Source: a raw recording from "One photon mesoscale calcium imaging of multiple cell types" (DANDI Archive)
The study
A collection of one-photon widefield recordings of the dorsal cortex of mice expressing GCaMP6 in one neuron class: excitatory cells (awake and anaesthetised) or PV, SOM or VIP inhibitory interneurons (awake). It was made so that cortex-wide activity can be compared across brain states and cell types.

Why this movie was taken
It is one of the awake VIP-interneuron recordings, not chosen for its content, and may be uneventful. No stimulus or behaviour is recorded. Both hemispheres are seen from above, front at the top. Left: raw fluorescence at 470 nm excitation (calcium-sensitive), vessels dark. Right: 470 nm dF/F minus 395 nm dF/F (largely calcium-insensitive reference), brighter meaning more calcium, from -4.2% (black) to +27.7% (white), so zero is dark grey. Baseline is each pixel's median in this clip, not a known resting state. The signal is pooled; single cells are not resolved. Each wavelength was taken at 10 Hz; three raw frames are averaged per movie frame (0.3 s), giving 200 frames from 0 to 59.7 s, excerpted from a longer run. Images are shrunk, and the right panel smoothed; motion and bleaching are uncorrected. Vessel-shaped changes and flicker outside the brain are residual blood or movement signals. Scale is not reliably known.

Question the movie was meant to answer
How, if at all, does pooled VIP-interneuron calcium vary over time and across the dorsal cortex of an awake mouse?

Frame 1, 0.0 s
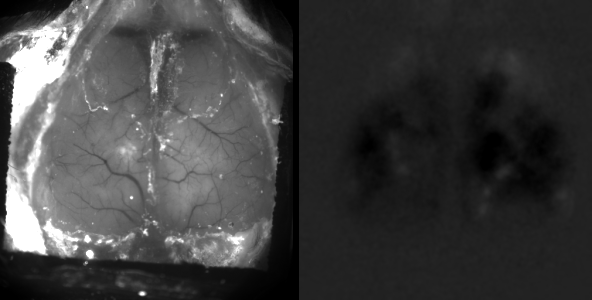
The dorsal cortex of an awake mouse is seen here from above, with both hemispheres meeting at the midline and surface vessels branching over them. Only VIP interneurons carry GCaMP6. They make up a few percent of cortical neurons and lie mostly in the upper layers, so each pixel pools calcium from many cell bodies and their processes. In other work, VIP cells are excited by long-range cortical input and by acetylcholine, often during running, whisking or arousal. They mainly inhibit SOM interneurons, which is thought to release pyramidal dendrites from inhibition (PMC7591255), although that outcome depends on context (PMC5030095). The recording asks whether this population rises and falls across the whole cortex together or area by area.

At the start, VIP calcium is at or below its clip median over most of the cortex, with no region strongly active; only the lateral frontal tips of both hemispheres lie slightly above it, by about 1-3%. The lowest signal lies in lateral, probably somatosensory, cortex of both hemispheres, and in a medial central patch and a frontal patch of the right hemisphere. Posterior cortex, probably including visual areas, sits near its median. This suggests a relative lull in VIP firing, uneven between areas and deeper on the right, although a median raised by later activity or by bleaching would also shape it. Without behavioural data, the animal's arousal is unknown.

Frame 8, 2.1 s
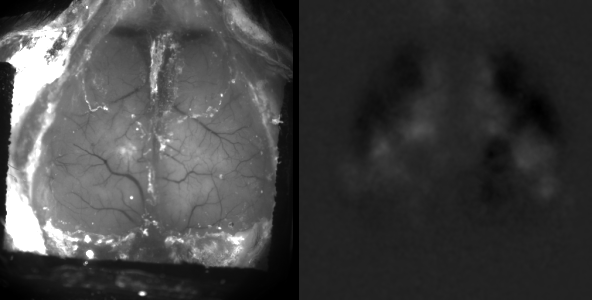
VIP interneurons come out of the opening lull area by area rather than all together. The low first deepens briefly, then within about a second calcium recovers in medial cortex of both hemispheres. By 1.5 s it is slightly above median in strips beside the midline and in a paired medial patch, probably medial motor and adjoining sensorimotor cortex, stronger on the left. At 2.1 s a second pair of patches brightens farther lateral and posterior, probably in posterior somatosensory cortex, with the right one rising sharply in the last step. Anterolateral cortex stays low on both sides, as does a smaller remnant of the right central patch.

The mirrored positions favour neural drive over local blood signal. Callosal or shared thalamic input could recruit matching areas in this way, whereas a uniform arousal signal alone would not explain why neighbouring areas diverge. The rises are only a few percent, so this is modest regional recruitment, and its behavioural trigger is unknown.

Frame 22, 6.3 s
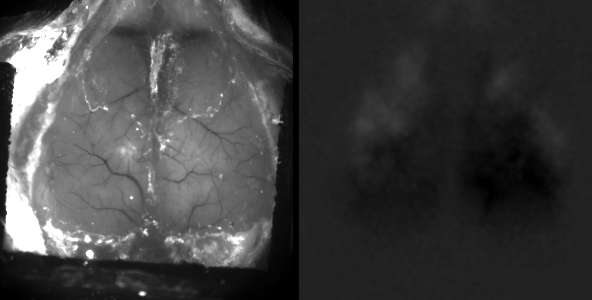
VIP interneurons shift their activity between cortical areas within seconds, ending with roughly the reverse of the front-to-back pattern at 2.1 s. The anterolateral low has largely faded by 2.7 s, and paired frontal patches, probably motor cortex, climb from then to a peak near 3.3 s, higher on the right (about 4%) than on the left (about 1.5%). These weaken as calcium builds in right posterior parietal cortex, spreading by 4.8 s into central and posteromedial cortex, with a weaker mirror-image patch on the left. The right side then falls below median by 5.7 s while the left patch lingers. At 6.3 s posterior cortex is low on both sides, deeper on the right, while anterolateral cortex is slightly raised, mainly on the left.

Sequential, partly bilateral recruitment suggests changing long-range cortical or thalamic input, though a shared arousal signal could add to it. The quick fall fits reduced firing as GCaMP6 calcium signals decay. The right posterior dip reaches almost 4% in the raw 470 nm signal while the 395 nm reference, inferred from the two panels, hardly changes, so delayed blood inflow does not readily explain it.

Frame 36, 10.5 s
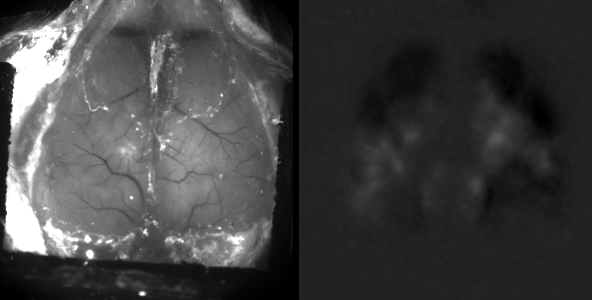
VIP interneurons swing from a posterior low, through a broad lull, back to posterior-weighted activity like that at 2.1 s. The posterior low eases early in visual cortex but stays deep in right parietal and posteromedial cortex until about 7.2 s, when paired frontal patches are briefly raised by about 2%. Right posteromedial calcium then climbs from about 4% below median to 2-3% above it between 6.9 and 7.8 s, together with right central cortex, probably medial sensorimotor, and a weaker left counterpart. This fades by 8.4 s as frontal and lateral cortex fall, and by 9.0 s much of both hemispheres is low, deeper on the right. Small patches persist, then between 9.9 and 10.5 s calcium rises quickly in mirrored central and somatosensory-parietal territory, while frontal and anterolateral cortex stay low.

The broad lull could reflect a brief dip in shared excitatory or cholinergic drive. The mirrored recovery, confined to some areas, suggests region-specific cortical or thalamic input on top. The return of a front-weighted low beside posterior activity hints at a recurring network pattern, though two instances are few. The sharp swing at right posteromedial cortex is about as large in raw 470 nm fluorescence as after subtraction, so it is probably not mainly residual blood signal, despite nearby vessels.

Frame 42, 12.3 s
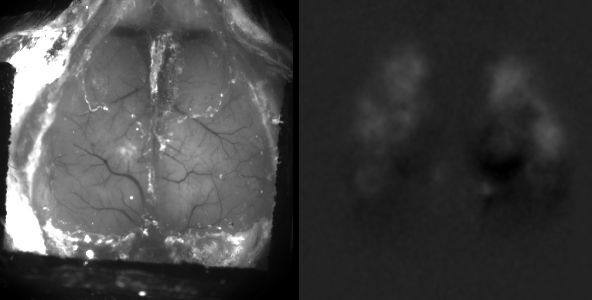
VIP interneurons again hand activity from posterior to frontal cortex, reversing the 10.5 s pattern within two seconds. Calcium first strengthens in right central, lateral parietal and posteromedial cortex, where a focal rise peaks near 11.1 s. The left counterparts are weaker and soon fade. The frontal and anterolateral low eases gradually until 12.0 s, then calcium climbs to about 4% above median within about 0.3 s in mirrored frontal and lateral patches, probably motor and anterior somatosensory cortex.

This abrupt, bilateral onset fits a synchronous burst of VIP firing better than slow blood-volume change. Callosal, thalamic or cholinergic input could drive it, perhaps with a movement, but behaviour is unrecorded. A front-weighted pattern like that at 6.3 s has now returned, though front and back do not simply mirror each other from moment to moment.

Right parietal cortex falls below median from 11.7 s, and deepest at 12.3 s. The raw 470 nm signal drops by about 4% there while the inferred 395 nm reference falls by less than 1%, so reduced VIP firing explains this low better than blood inflow after the nearby activation.

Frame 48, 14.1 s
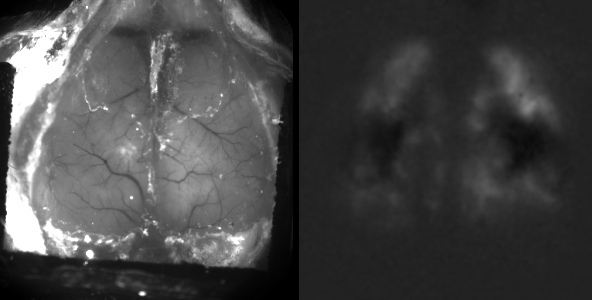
VIP interneurons sustain the frontal burst and then recruit posterior cortex as well, so the two ends of the cortex are active together. Calcium in mirrored frontal and anterolateral cortex, probably motor and anterior somatosensory, builds until about 13.5 s, more strongly on the right (about 8% against 6% in frontal cortex), and has eased only slightly by 14.1 s. Holding this long suggests continued input rather than the decay of one brief burst. Between 13.5 and 13.8 s, calcium rises abruptly in parietal, posteromedial and probably higher visual areas of both hemispheres, again more on the right. This joint activity shows that the front-back opposition in earlier notes is not strict, and a shared drive may be recruiting areas at different delays.

The right parietal low moves laterally into probable somatosensory cortex, and a weaker mirror low deepens on the left. Both lie in or beside cortex active at 12.3 s. They are present in raw 470 nm fluorescence with almost no change in the inferred 395 nm reference, so reduced firing is likelier than delayed blood inflow. A dark right posteromedial streak at 12.9-13.5 s is vessel-shaped, but it too is mostly a 470 nm drop, so its cause stays open.

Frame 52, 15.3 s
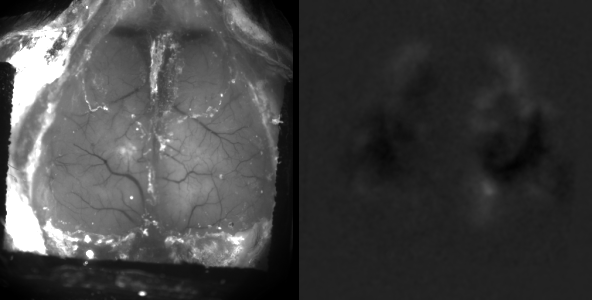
VIP interneurons come out of the joint frontal and posterior activation, and calcium falls across most of both hemispheres within about a second. In frontal and anterolateral cortex most of the drop comes by 14.7 s, leaving only faint mirrored patches at 15.3 s. The left posterior rise fades by about 15.0 s. The right medial central and posteromedial areas hold on longer, the latter shrinking to a small focus near a vessel. The reference falls slightly there as blood flows in, so subtraction adds about a fifth of the focus that remains at 15.3 s. This near-simultaneous decline fits withdrawal of a shared drive, with GCaMP6 decay smoothing the end of firing.

The right somatosensory low spreads posteromedially into parietal cortex that was slightly raised at 14.4 s, then partly recovers inside, leaving a dark crescent by 15.3 s. The left low persists but becomes shallower and more diffuse. Inhibition from SOM cells, known in other work to suppress VIP cells (PMC7591255), could produce such lows after activation. Delayed blood inflow explains little of them, because the raw 470 nm signal falls several times more than the inferred reference.

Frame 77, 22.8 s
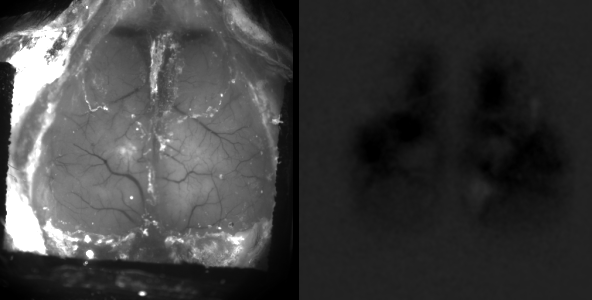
VIP interneurons fire in three regional bursts, then sink into a broad lull. By 16.5 s calcium is up in mirrored lateral patches, probably whisker or face somatosensory cortex, together with paired frontal patches, probably motor cortex. In other work these areas are strongly interconnected, so a sensorimotor event such as whisking could drive both, though behaviour is unrecorded. By 17.7 s the lateral patches have largely given way to mixed lows, while right parietal cortex swings from about 4% below median to almost 6% above it. On the left only a small central patch and weak posterior rises accompany it, so this second burst is strongly lopsided.

Most activity fades by 18.9 s, but right parietal cortex rises again from 19.2 s and hands over to right posteromedial cortex, probably retrosplenial or medial visual, where a focus peaks above 7% at 21.0 s. Meanwhile lows deepen in lateral and central cortex of both hemispheres and reach frontal cortex by 21.3 s. Once the focus fades, near 22 s, the lull covers most of both hemispheres and persists at 22.8 s, which fits withdrawal of shared excitatory or cholinergic drive. The lows are strong in raw 470 nm fluorescence, so blood inflow explains little of them. The focus at its peak is also a 470 nm rise, but by 21.6 s a falling reference, probably blood arriving after the burst, makes up about a third of what remains.

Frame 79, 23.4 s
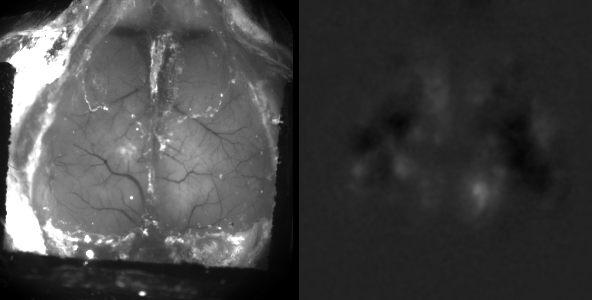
VIP interneurons break out of the lull abruptly but unevenly, with medial and posterior areas recovering before lateral ones. Within 0.3 s the frontal lows largely lift, calcium jumps in right posteromedial cortex, probably retrosplenial or medial visual, and weaker rises begin in left parietal and left medial frontal cortex. By 23.4 s the right focus has eased slightly, while the left patches strengthen, another appears in left lateral cortex and right frontal cortex turns faintly positive.

Such a fast, near-simultaneous onset at separate sites fits renewed shared excitatory or cholinergic drive better than slow blood-volume change. The right posteromedial focus reaches about 9% and is as strong in raw 470 nm fluorescence as after subtraction, so it probably reflects firing, although a vessel beside it may shape its curved outline.

Lateral, probably somatosensory, cortex stays low on both sides, shrinking on the left. Its VIP cells may lack the returning input or still be inhibited.

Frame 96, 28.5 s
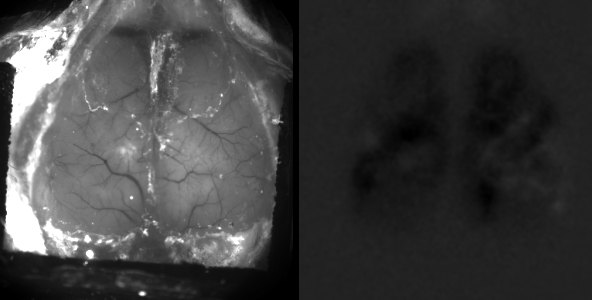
VIP interneurons complete another cycle from patchy recovery through widespread activation to a broad lull. Right posteromedial activity first strengthens and extends forward, then by 25.2 s is centred on parietal cortex, while the left posterior and lateral rise stays weaker and more diffuse. At 25.8 s a left central patch peaks as the right lateral low deepens. Right medial and posterior cortex then surges by 26.4 s, and between 26.4 and 26.7 s mirrored frontal and lateral patches join, so calcium is raised from frontal to posteromedial cortex in both hemispheres. Streaks in tissue outside the brain shift in that same step, so a movement may accompany the sensorimotor part. Recruitment of so many areas probably reflects shared excitatory or cholinergic drive added to regional input.

Most of the rise is gone by 27.6 s, leaving faint frontal remnants, but a right far-lateral patch, probably whisker or face somatosensory cortex, peaks at about 3.5% then and outlasts the rest. By 28.5 s both hemispheres are low, including frontal cortex. Withdrawal of shared drive fits this spread better than delayed blood inflow: right posteromedial cortex, strongly active at 26.7 s, falls 3% below median in raw 470 nm fluorescence with no drop in the inferred reference, which is raised over central cortex.

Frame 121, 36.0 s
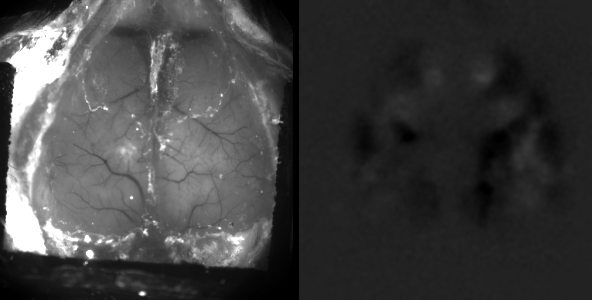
VIP interneurons stay in the lull for about four seconds, then fire in a mirrored sensorimotor burst that outlasts itself on the right. During the lull the low is not uniform: by 29.7 s calcium rises again in right far-lateral cortex and a small right frontal patch, and by 30.3-30.6 s weaker left lateral and left frontal counterparts are visible. A right anterolateral patch follows at 31.5-31.8 s. These fade by 32.4 s. The burst begins on the right at 33.0 s, and by 33.6 s calcium has climbed in oblique bands running from frontal into lateral cortex of both hemispheres, probably motor and somatosensory, while posterior cortex stays low. This resembles the sensorimotor pattern near 16.5 s, so whisking or another movement could be the trigger, though none is recorded.

The right band peaks near 34.2 s and is still strong at 34.8 s, when the left has largely faded, suggesting longer-lasting input there. At 36.0 s a right somatosensory remnant and paired medial frontal patches persist. Focal lows in left central and right parietal cortex adjoin recently active areas. They reach about 3.5% below median in raw 470 nm fluorescence while the inferred 395 nm reference is flat, so renewed inhibition or lost drive is likelier than delayed blood inflow.

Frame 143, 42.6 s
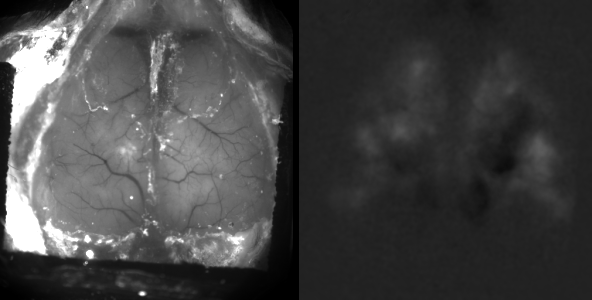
VIP interneurons keep frontal cortex active for several seconds while posterior and somatosensory cortex swing between low and high, so the regions can uncouple. The burst first spreads on the right, from a medial frontal focus at 36.9-37.2 s into anterolateral cortex by 38.1 s, as the right central-parietal low deepens. By 39.3 s the activity is weaker and more bilateral. Parietal and posteromedial cortex of both hemispheres then rises with it, by about 2-3% on the left at 39.9 s, so both ends of the cortex are active while lateral cortex falls on both sides. Posterior activity wanes, and at 40.5 s mirrored frontal strips, probably motor cortex, border deep lateral lows. These lift: right central cortex recovers by 41.4 s, and by 42.6 s left central-lateral and right lateral patches join the frontal activity.

Sustained motor-area input with delayed somatosensory recruitment would fit this order, perhaps around a movement, though behaviour is unrecorded. The lateral lows reach 3-4% below median in raw 470 nm fluorescence with little change in the inferred 395 nm reference, and the left one follows no clear local rise. Reduced drive or SOM inhibition therefore explains them better than delayed blood inflow. The remaining right parietal low lies near vessels, so its cause stays open.

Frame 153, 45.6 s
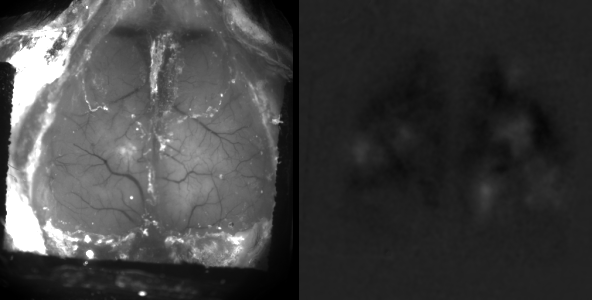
VIP interneurons hand activity from frontal to posterior cortex, mainly on the right, reversing the front-weighted pattern of 40.5 s. Until 43.5 s mirrored frontal activity holds while right parietal and posteromedial lows deepen, with a weaker left posteromedial counterpart. By 44.1 s left frontal calcium has largely faded and a right posterolateral patch has strengthened. Right posteromedial cortex, probably retrosplenial or medial visual, then swings from its deepest low of this stretch, near 43.8 s, to a focal peak by 45.0 s, with smaller patches in left central and posterolateral cortex. At 45.6 s that focus is shrinking and frontal cortex is low on both sides, while right central and left lateral remnants persist.

Staggered onsets suggest regional cortical or thalamic input, with the later frontal fall reflecting withdrawn drive. The posteromedial swing is almost as large in raw 470 nm fluorescence, so it is mainly calcium. The inferred 395 nm reference falls there by about 2% some 0.6 s after the peak, as expected when blood follows firing, and its subtraction makes the focus appear to fade more slowly than it does.

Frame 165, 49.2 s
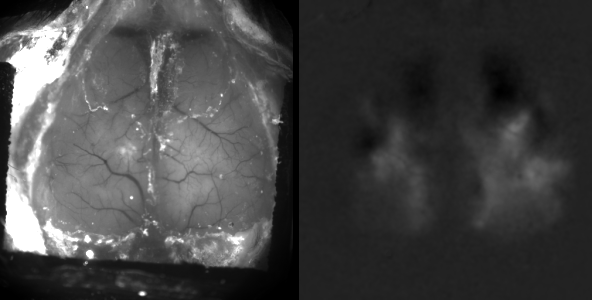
VIP interneurons move from scattered patches to broad, bilateral posterior activity while frontal cortex stays low, the most extensive posterior-weighted pattern yet. The right posteromedial focus is gone by 46.2 s, as a right central patch, probably somatosensory, peaks and then weakens. Left lateral patches last longer and by 47.4 s spread into a faint arc around parietal cortex. Weak calcium rises appear in posterior cortex on the left by 47.4 s and on both sides by 47.7 s, sag until 48.3 s, then build steadily. By 49.2 s they have grown into mirrored central, parietal and probably visual territory, stronger on the right.

Tissue outside the brain first shifts repeatedly at 48.6-49.2 s, as this build-up starts, so the animal is probably moving, although which comes first cannot be told. A rise over more than half a second suggests sustained thalamic or cortical input to posterior areas, perhaps with cholinergic drive. The frontal low reaches about 4% below median in raw 470 nm fluorescence near 48.0 s, with the inferred 395 nm reference nearly flat, so reduced drive or SOM inhibition explains it better than delayed blood inflow, although fine vessel-like lines crossing the active areas show that blood subtraction is incomplete.

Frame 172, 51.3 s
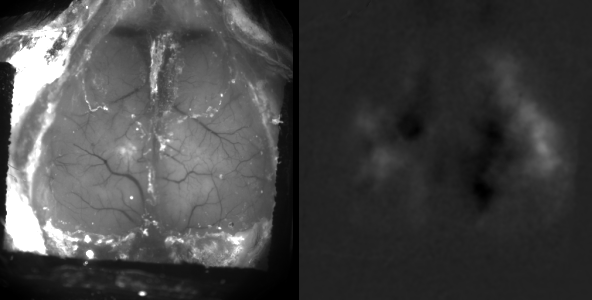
VIP interneurons shift their activity from posterior into lateral cortex, so the front-back opposition turns into a lateral-medial one. The posterior pattern holds until about 49.8 s. On the right, calcium then withdraws from medial cortex while the central patch moves outward. Probable visual cortex fades mostly after 50.7 s. By 51.3 s an oblique band, probably somatosensory with adjoining motor cortex, is active, and its frontal end appears largely in the last 0.3 s. Left lateral cortex, low at 49.2 s, becomes weakly active, giving a fainter counterpart.

This resembles the sensorimotor band at 33.6 s and suggests that input moves between neighbouring networks, perhaps around a movement, though a travelling wave is also possible. Frontal lows ease as lows deepen in left central and right medial central-to-posteromedial cortex. These adjoin or overlap the earlier active territory. Delayed blood inflow is an unlikely cause, because the inferred 395 nm reference is brighter than usual there, by about 1.5%. Subtracting it deepens the lows, but roughly half of each remains in raw 470 nm fluorescence, which fits withdrawn drive or SOM inhibition.

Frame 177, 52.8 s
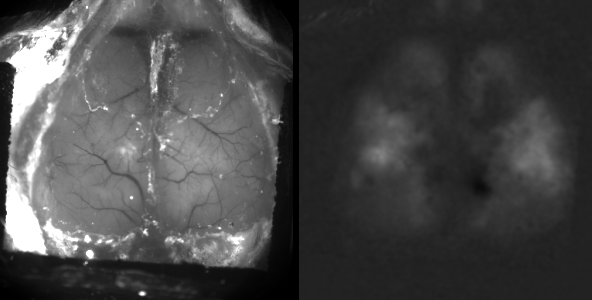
VIP interneurons turn the lopsided lateral activity into a mirrored, widespread activation, the strongest bilateral somatosensory recruitment so far. Until 51.6 s the right band still dominates, with right frontal cortex already about 4% above median, and the medial lows deepen slightly. Between 51.6 and 51.9 s, calcium jumps in left frontal, anterolateral and lateral cortex, completing the pair of frontal patches, while the left central and right medial lows begin to lift. Frontal calcium eases slightly after 52.2 s, but both lateral areas, probably somatosensory, stay high and spread inward, and posterior cortex, probably visual, becomes weakly active by 52.8 s.

The abrupt spread to the left fits shared cholinergic or excitatory drive joining the earlier regional input better than a travelling wave. Tissue outside the brain starts to shift again at 51.6 s and keeps shifting, so a movement probably begins with this event, though the recording cannot show whether it leads. In other work, VIP cells in visual cortex are strongly driven by locomotion (PMC7591255). The left central low lifts within about 0.3 s, so withdrawn drive or SOM inhibition now seems likelier there than delayed blood inflow. The right posteromedial spot shrinks but persists near vessels, with the raw 470 nm signal only about 1% low.

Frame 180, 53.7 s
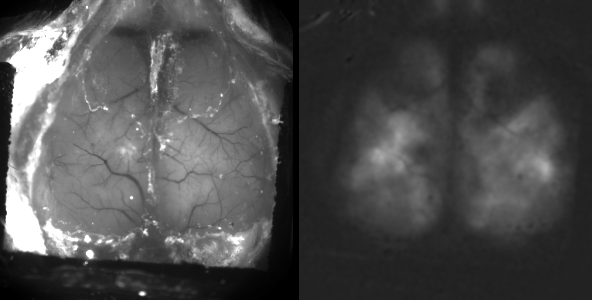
VIP interneurons extend the sensorimotor activation into posterior cortex, so nearly the whole dorsal surface of both hemispheres is now active together. Calcium in parietal and probably visual cortex climbs steadily on both sides, and fastest after 53.4 s. Left somatosensory activity strengthens and spreads anteromedially, while the right peak settles in posterolateral cortex as calcium fills in toward the midline. Frontal cortex stays only modestly raised, at about 3%, so this is not a uniform gain.

Somatosensory recruitment followed by posterior recruitment fits a shared, sustained drive, probably cholinergic or excitatory, reaching areas with different delays or strengths. In other work, locomotion recruits VIP cells strongly, in darkness as well as during vision (PMC5030095). Streaks at the tissue edge outside the brain, already shifting since 51.6 s, shift more and more through this interval, so movement grows together with the activation and remains a plausible companion or trigger. The right posteromedial low disappears mostly within 0.3 s and calcium there keeps climbing, favouring renewed firing over slow blood clearance, though sharper vessel lines mean motion or blood signal also contributes.

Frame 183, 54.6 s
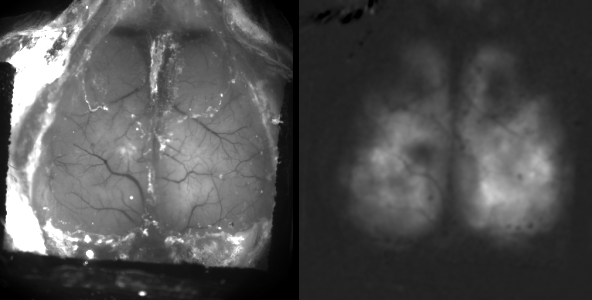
VIP interneurons keep the widespread activation going while its peak moves from somatosensory toward posterior cortex. On the right, calcium climbs steadily, fastest at first in a posteromedial focus, probably medial visual or retrosplenial, which by 54.0 s rivals the posterolateral peak and from 54.3 s exceeds it. Left posterior cortex also fills in more evenly as the left somatosensory peak softens, while frontal cortex stays modest and fades slightly on the left.

This fits sustained shared drive, probably cholinergic or excitatory, with posterior input still growing as some somatosensory input wanes; GCaMP6 summation would also prolong the rise. Edge flicker outside the brain is strong at 54.6 s, so the mouse is probably moving. Dark vessel lines cross the active areas, but the broad rise is not vessel-shaped.

A left central-parietal spot rises only about 3% inside territory that is up about 8%. It coincides with a bright patch in raw fluorescence, so static signal dilutes dF/F there. That patch is only about one and a half times as bright as its surroundings, however, so dilution explains part of the gap, and weaker VIP activity or expression may explain the rest.

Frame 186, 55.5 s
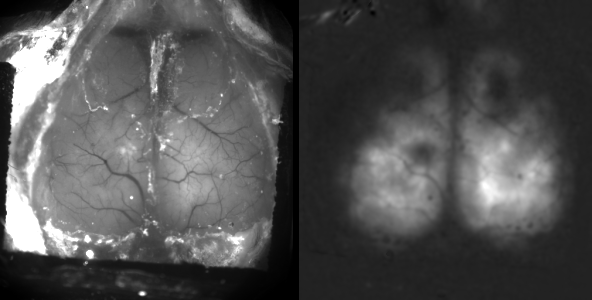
VIP interneurons hold posterior cortex highly active while frontal recruitment wanes, so the widespread activation narrows back toward a posterior-weighted pattern. The right posteromedial focus, probably medial visual or retrosplenial, climbs fastest by 54.9 s, is strongest around 55.2 s, when its core briefly touches the display ceiling, then roughly plateaus. Left posterior cortex rises more gently and evenly, and a small right central focus sharpens by 55.5 s. Meanwhile, calcium fades in lateral frontal and anterolateral cortex on both sides, leaving weak medial frontal strips.

This divergence argues against one uniform drive simply ending. Continuing thalamic, cortical or cholinergic input to posterior areas, as frontal and anterior sensorimotor input falls, fits better. The plateau suggests that new calcium entry now roughly balances clearance, though slow GCaMP6 decay could hide an early fall in firing. The inferred 395 nm reference stays nearly level in anterolateral cortex during the fading, so blood inflow does not explain it. Over posterior cortex the reference has fallen by about 3%, so part of the displayed height there comes from its subtraction, but the raw 470 nm rise is far larger.

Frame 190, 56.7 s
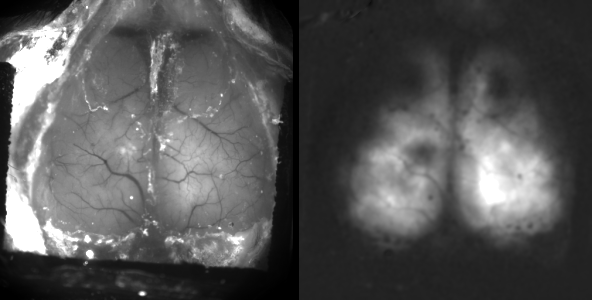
VIP interneurons in right posterior cortex are driven again after a brief pause, so the 55.5 s plateau was a lull within a longer event rather than its peak. Right posteromedial calcium sinks slightly until about 56.1 s, while left visual cortex keeps rising. Then calcium climbs quickly on both sides: the right posteromedial focus, probably medial visual or retrosplenial, expands forward and laterally and reaches the display ceiling from 56.4 s, hiding its true peak, and right parietal cortex gains almost 5%. Left central cortex, probably somatosensory, gains about 4%, and medial strips running toward frontal cortex strengthen in both hemispheres. Lateral frontal cortex stays only 1-2% above median.

This stepwise growth suggests a second, bilateral volley of cortical or thalamic input, largest in right posteromedial networks, on top of sustained, perhaps cholinergic, drive. GCaMP6 summation would let it build on remaining calcium. Flicker outside the brain is strong at 56.1 s, just before the climb, and weaker during it, so a movement may help trigger the volley, but movement artefact is an unlikely main cause. Nearby vessels may still sharpen the focus, but its spread into surrounding cortex favours VIP firing.

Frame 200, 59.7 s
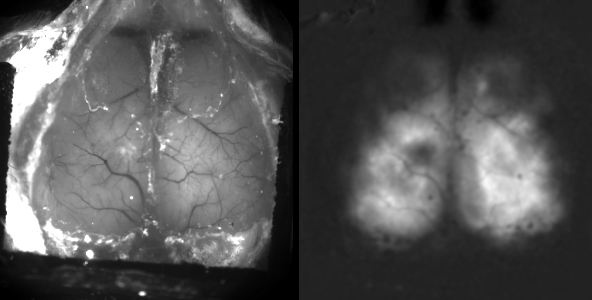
VIP interneurons hold posterior and central cortex near the strongest level of the clip for about two more seconds, then begin to come down on the right. The right posteromedial core at the display ceiling shrinks until 58.2 s, while calcium spreads through right parietal and central cortex. At 58.5 s the area at the ceiling is larger than at any other time, and it then shrinks until none is left at 59.7 s. On the left, a central patch, probably somatosensory, strengthens from 58.2 s to about 59.1 s, and probable visual cortex peaks with it, while the medial frontal strips ease on both sides. By 59.7 s the right side has dimmed most and the hemispheres are more alike, though both remain well above median and frontal cortex is still 2-4% up.

Waning posteromedial input with later central recruitment fits activity passing between connected areas under a sustained, perhaps cholinergic, drive. The slow decline could be reduced firing smoothed by GCaMP6. Blood has followed the activity, because the inferred 395 nm reference is about 3% down over posterior cortex, so its subtraction lifts the displayed values slightly. Mirrored dark patches that deepen in front of the cortex from 58.2 s, probably over the olfactory bulbs, are a raw 470 nm drop without a matching reference fall, so blood alone does not explain them. The clip ends before recovery, so the event's full duration is unknown.

